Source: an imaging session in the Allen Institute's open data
# A repeated film changes which interneurons are active in visual cortex

A mouse watched the same 81-second film twenty times. The average activity of the inhibitory neurons in its primary visual cortex changed by only a few percent. That average hid larger shifts. Many cells near the surface faded, most deeper cells grew stronger, and a few sparsely active cells began to respond at scenes they had at first ignored. When different footage appeared, much of this was undone within two minutes.

Depth mattered in a second way. Seven times the circuit dropped into a long quiet spell. The upper interneurons then lost much of their activity, while the deepest kept most of theirs, and cells throughout the column fluctuated more closely together. These cells appeared to carry at least three things at once: what was on the screen, whether it had been seen recently, and what state the brain was in.

## The circuit and the experiment

Cortical interneurons fall into a few families. Parvalbumin (PV) cells inhibit the cell bodies of excitatory neurons, and somatostatin (SST) cells inhibit their dendrites. VIP cells mainly inhibit other interneurons, especially SST cells, which inhibit them in return. Neurogliaform cells, common in layer 1, supply slow and diffuse inhibition. VIP and neurogliaform cells are concentrated near the surface, and PV and SST cells become more common with depth.

In this seven-month-old female mouse, the calcium indicator jGCaMP8s was targeted to all inhibitory families together. No cell's family is known, so every such assignment below is a guess. A two-photon microscope followed 677 cell bodies in a column 400 µm wide, at eight depths, 9.5 times a second. "Upper" means the 339 cells at 45–154 µm, and "lower" the 338 at 216–342 µm. The "deepest" are the 172 at 297 and 342 µm, probably near the border of layers 3 and 4. Activity is given as a percentage change in fluorescence, or as ΔF/F, the fractional rise above a cell's baseline.

This was a passive viewing session in the Allen Institute's learning project. The mouse saw 26 minutes of clips shown once each, then 27 minutes of the repeated film, then 24 more minutes of once-shown clips. I call those clips "fresh", although the mouse may have seen them on another day. The pictures, running speed and pupil size were not available. The "active" and "quiet" states are therefore defined by the neurons themselves, as two distinct levels of upper-cell activity. The circuit was active 74% of the time, and results refer to that state unless stated otherwise.

## Nearly every interneuron follows the film

All but one of the 677 cells repeated their response from showing to showing better than time-shifted controls. The median correlation between two single showings was 0.57. The population identified the correct half-second of a held-out showing, out of 162 possibilities, 96% of the time. Twenty randomly chosen cells managed 55%.

Most cells were continuously active, and the film moved them up and down around a raised level. This is expected of neurons that pool input from many excitatory neighbours. Any such pooling leaves enough differences between cells to distinguish one moment from the next.

## Repetition weakens some cells and strengthens others

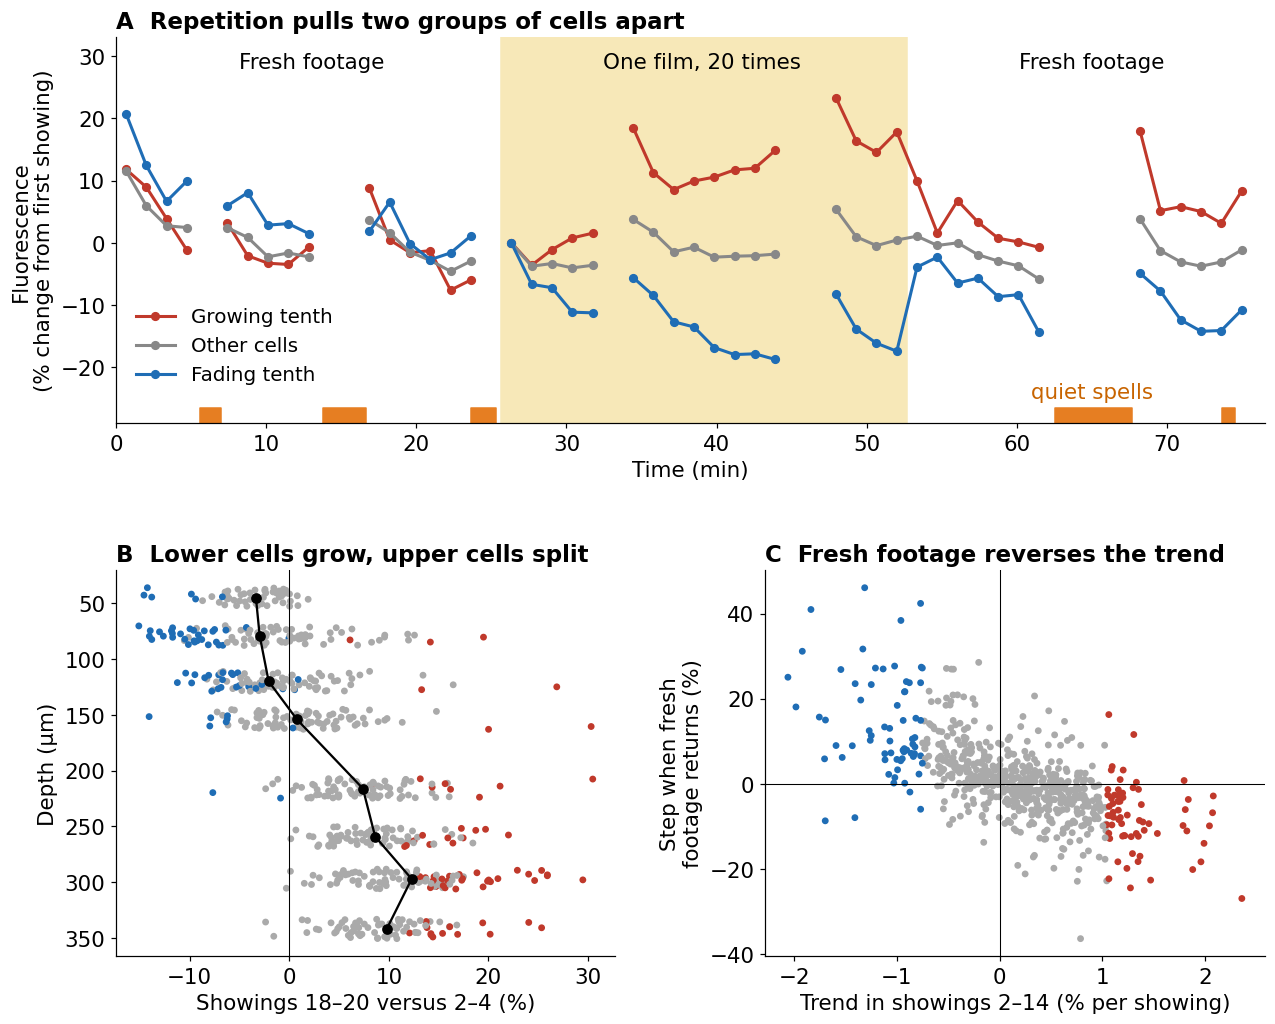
Between the first showing and the last three, 81% of upper cells declined and 84% of lower cells rose, while the population's mean fluorescence changed by less than 1%. But the first showing came just after a quiet spell, when most cells are briefly more active. Showings 2 to 4 are a fairer reference, since they followed a spell by about as long as the last three did. Against them the mean rose 4%. Of the lower cells, 98% grew, and the median change was 9%. The upper cells were divided: 63% declined, and the median fell only 2% (panel B).

The extremes moved further. The tenth of cells with the steepest downward trend over showings 2 to 14 ended 16% below their first showing and 9% below showings 2 to 4. Of these 68 cells, 66 were upper cells. The tenth with the steepest upward trend ended 16% and 18% above the same references, and 61 of these 68 were lower cells.

Bleaching or slow drift could produce such trends, but would not reverse when the film changed. In the first four minutes of fresh footage, the fading cells rose by 13% and the growing cells fell by 9%. About nine in ten cells of each group reversed, and the fading cells had made most of their rebound within 30 seconds. Across all cells, the earlier trend predicted the opposite step, with a rank correlation of −0.69. Between stretches of fresh footage, that correlation was typically near zero, although it reached −0.5 around one quiet spell. The reversal appeared at each of the eight depths, and the changes were several times larger in cell bodies than in the surrounding tissue.

The content of the film is an unlikely explanation. On its first showing, both groups were within about 2% of their level during the preceding clips. A simple surge of arousal also fits poorly. Leaving a quiet spell raised both groups, whereas fresh footage moved them in opposite directions. The correlation remained −0.53 after allowing for each cell's depth, state sensitivity and film preferences. Subtler changes in running or gaze cannot be excluded.

Some observations go against a pure memory of the film. The fading cells drifted downward over the whole session, and a quiet spell restored much of their lost activity with no change of film. Also, only about half of the average difference between upper and lower cells reversed. The two halves were imaged through separate optical channels, so the remainder could be instrumental.

Other work offers a mechanism. When a grating becomes familiar over days, SST cells in layer 4 respond more and PV cells less, and a new grating reverses this (Hayden and colleagues, 2021). VIP cells are driven by novel images and suppressed by familiar ones (Garrett and colleagues, 2020). My guess is that the fading cells include VIP cells and the growing cells include SST cells. Their mutual inhibition would turn a small loss of drive to one into a gain for the other. If so, a shift usually studied across days can begin within minutes. The match is incomplete, because nearly all of the deepest cells grew, and they should include PV cells.

## Sparse cells gain responses to particular scenes

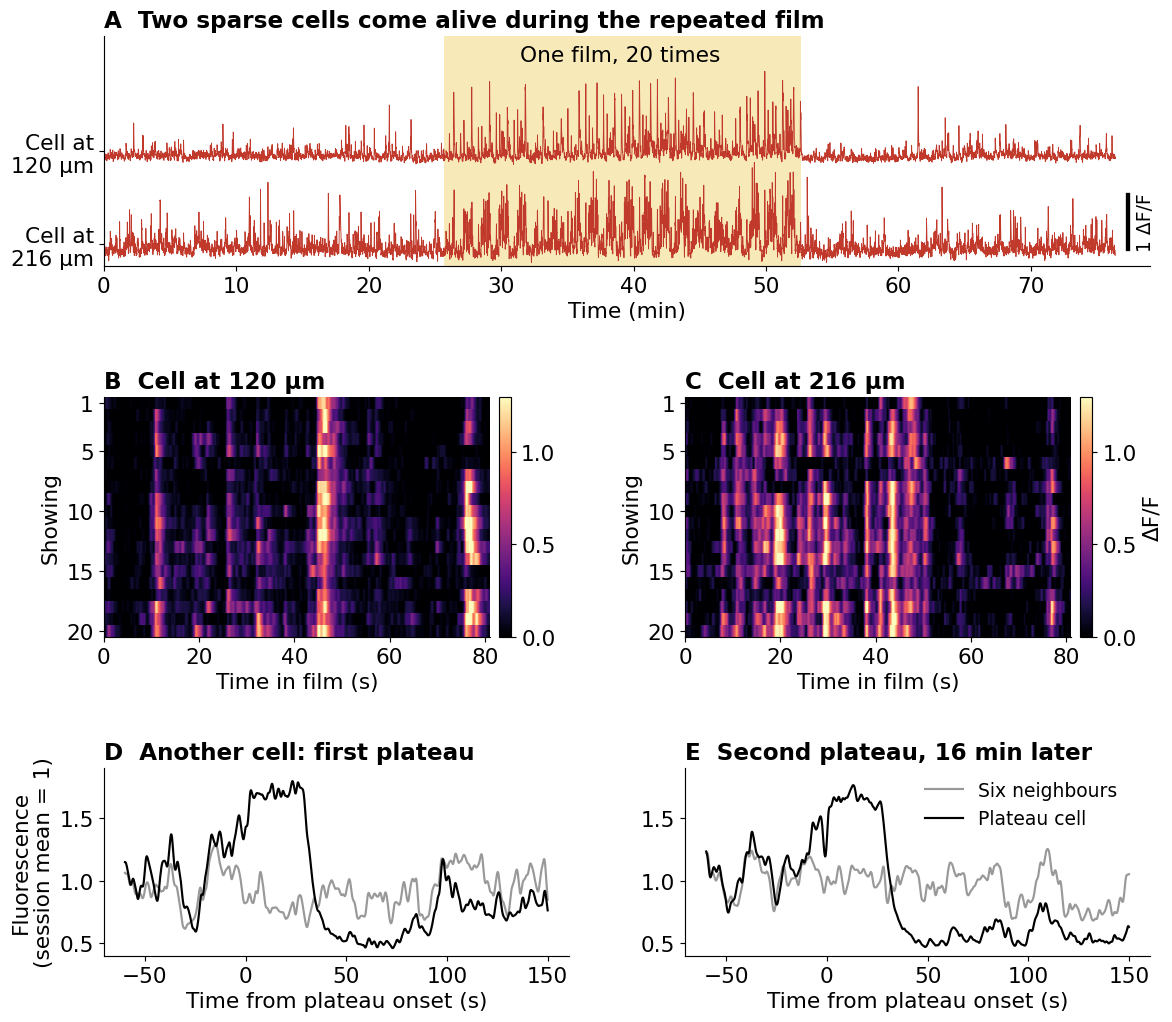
Twenty-four cells stood out during the opening clips because their activity came in occasional peaks above a low baseline. Excitatory neurons also behave this way, so stray labelling of a few is possible. Twenty of them grew during the repeated film, and nearly all fell when it ended. The typical gain was about 8%. They broke the depth rule: 14 of the 18 in the upper half ended above their first showing, against 19% of upper cells overall.

Two of the clearest examples are shown in panels A to C. A cell at 216 µm produced 2 large calcium transients per minute during the opening clips and 3 per minute on the first showing. It produced 8 per minute over the next four showings and 11 over the last three. With fresh footage it returned to 2. A cell at 120 µm went from 0.8 per minute in the opening clips to 2 on the first showing and 6 in the last showings, then dropped below 1.

In these two cells the growth was specific to moments in the film. The shallower cell's response near second 46 stayed at about 1.0 ΔF/F from first showing to last. Its response near second 77 rose from 0.27 to about 1.05. A uniform rise in gain, or a change of focus, would have scaled both. Strengthened excitatory inputs could do this, as could the loss of inhibition that had masked a weak input, or a shift of gaze. The recording cannot separate them.

## One cell twice locks into a plateau

Another cell at 216 µm normally followed the film well, with a correlation of 0.75 between showings. Twice during the opening clips, 16 minutes apart, it climbed to about 1.65 times its mean fluorescence and stayed there, for 31 and 28 seconds (panels D and E). Each time it then collapsed to about 0.55 times its mean for roughly a minute or longer. The first collapse fell within a quiet spell, but went well below the cell's usual quiet level of 0.8. Its six nearest neighbours and the surrounding tissue showed no plateau, which argues against movement or a shared input. Afterwards the cell resumed normal responses. At other times two shallower cells, about 70 µm apart, twice held plateaus near 1.5 times their mean and ended them together.

Some neurogliaform and fast-spiking interneurons can enter "barrage firing", in which prolonged excitation triggers spiking that outlasts the input (Suzuki and colleagues, 2014). These episodes may be a naturally occurring case. So few events make this only a suggestion, and a calcium plateau need not mean spikes.

## Quiet spells turn down upper cells and synchronise the column

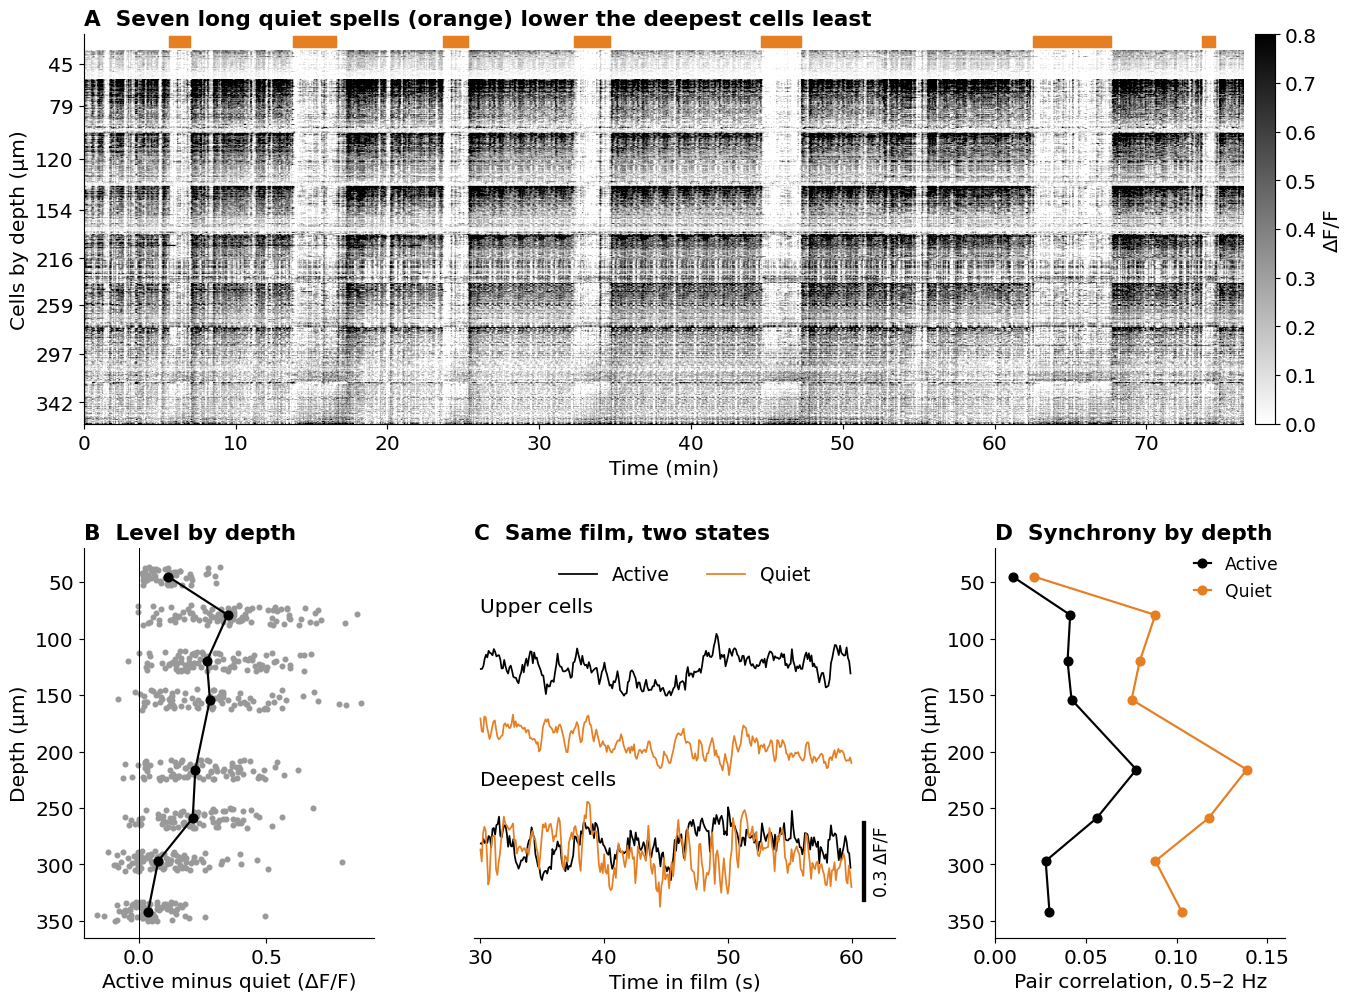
The seven long quiet spells lasted from 51 to 308 seconds, some with brief interruptions. Two fell within the repeated film, where the same frames could be compared across states. Separate halves of the upper population agreed on the state 99% of the time.

In all, 84% of cells were significantly more active in the active state, with the state judged from cells at other depths. The median difference was 0.26 ΔF/F in upper cells, 0.22 at 216–259 µm, and only 0.05 in the deepest cells. It peaked at 79 µm and was smaller in the dim cells at 45 µm. Just 25 cells preferred the quiet state, and 21 of them were among the deepest.

The deep cells were not simply harder to see. The film modulated them as strongly as it did upper cells, with a standard deviation of 0.16 ΔF/F in both. The gradient also held for identical film frames. It was shallower when light from the surrounding tissue was left in, but steepest among the cells that stood out most brightly from their background.

What changed most in the deepest cells was their timing. In every long quiet spell, their shared fluctuations at 0.5–2 Hz grew 1.5 to 1.8 times larger (panel C). The mean correlation between pairs in this band rose from 0.03 to 0.09. Nearly all of these cells rose and fell together, whereas a shift of focus should brighten some and dim others. Because the deepest cells played no part in defining the states, this is separate evidence that the network had changed its mode.

The synchrony reached through the whole column (panel D). Pair correlations roughly doubled in upper cells, from 0.03 to 0.07, and at 216–259 µm, from 0.07 to 0.13. The average fluctuations of the upper and deepest cells correlated at 0.76 during quiet spells, which suggests a common drive.

The film came through less clearly. The typical cell's usual film response shrank to about half its size. Its correlation with its average active response fell from 0.70 to 0.40. With each cell's drop in level allowed for, the population identified the right half-second 60% of the time instead of 96%. A change in gaze or a partly closed eye could contribute to this loss.

The two states probably correspond to running or alertness on one side and rest on the other. In identified interneurons of this area, most VIP cells and many in the neurogliaform-containing Lamp5 family favour running, while PV cells on average favour synchronised rest. These preferences track the cells' acetylcholine receptors (Bugeon and colleagues, 2022). A mixture of families that changes with depth would produce the gradient seen here.

## Activity overshoots after each quiet spell

The return to the active state came with little warning. Over the last half-minute of a spell, the upper cells crept from about 0.04 to 0.08 ΔF/F on average, and the deep fluctuations continued. The upper cells then climbed to about 0.5 within six seconds.

The population overshot its eventual level. After all six spells that could be followed for long enough, fluorescence in the first minute was 6–10% higher than three to five minutes later. The excess decayed with a time constant of roughly 80–100 seconds. Film content cannot account for it. The showings just after the two mid-film spells ran 6% and 8% above those just before, and about 90% of cells took part.

The deepest cells overshot too, by 5–14%, although their sustained level barely distinguished the states. They seem to register the onset of activity more than its continuation. Recovery from adaptation during rest could cause this. So could a burst of neuromodulator release, or vigorous running at the start of each bout.

## A small group is active when the rest fall back

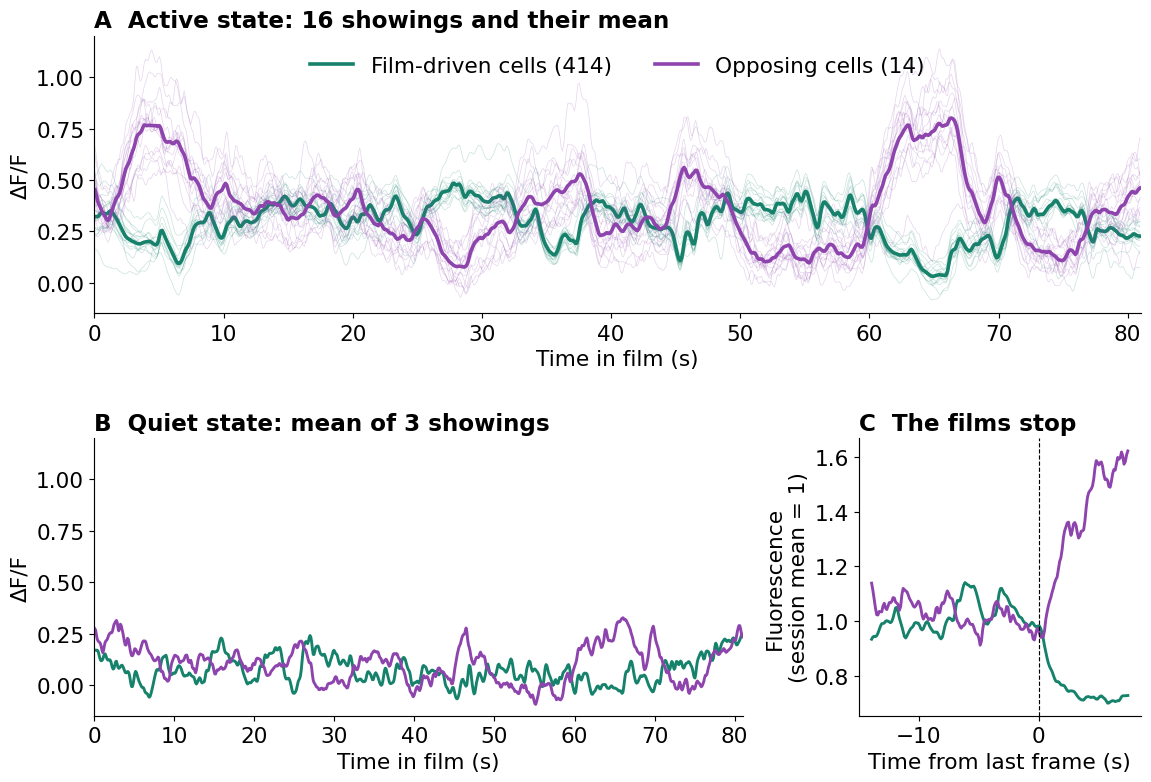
During fresh footage, 414 cells clearly followed one shared pattern of rises and falls. Fourteen cells, scattered from 79 to 342 µm, clearly ran against it. They did so again in the repeated film, which played no part in choosing them. There the two groups' average responses correlated at −0.78, while time-shifted controls never went below −0.40. The tissue around the opposing cells followed the majority, and the correlation was still −0.73 with its light left in, so neither stray light nor its removal produced their signal.

In the seven seconds recorded after the films stopped, 99% of the majority cells fell, and the group lost 29% of its fluorescence. Thirteen of the 14 opposing cells rose, and their group gained 38%. The film had apparently been holding them down. Their inferred firing mirrored the majority with a lag of 0.2–0.3 seconds, although calcium signals give only rough timing.

These cells are the end of a continuum. As many as 118 cells ran against the majority within the repeated film, but only 50 of those rose when the films stopped. Many of them may just prefer different scenes.

The opposition concerned the picture, not the brain state. Twelve of the 14 cells preferred the active state, like most others. Their departures from their usual response correlated positively with the majority's, at 0.34. Within single showings, the two groups correlated at a median of −0.65 when active, but between −0.10 and +0.21 when quiet. A weakened opposition survived in the quiet average.

One possible arrangement is that arousal excites both groups, while visually driven interneurons inhibit the opposing cells. VIP cells are known to be active during running and suppressed by high contrast, with tuning complementary to that of SST cells (Millman and colleagues, 2020). However, 12 of the 14 opposing cells grew with repetition, whereas I guessed above that VIP cells fade. Either VIP cells include groups with opposite responses to repetition, or one of the two guesses is wrong.

## What this session suggests

In this one column of one mouse, the active state raised most interneurons together, especially the upper ones. Repetition moved cells in opposite directions and changed the mean by only a few percent. Because different interneurons contact different targets, a nearly steady mean could conceal a large change in where inhibition lands, for example from other interneurons onto excitatory dendrites. That consequence is a guess, since no excitatory cells were targeted and the switch from repeated to fresh footage happened only once. The molecular identities of the fading, growing and opposing cells would test it most directly.

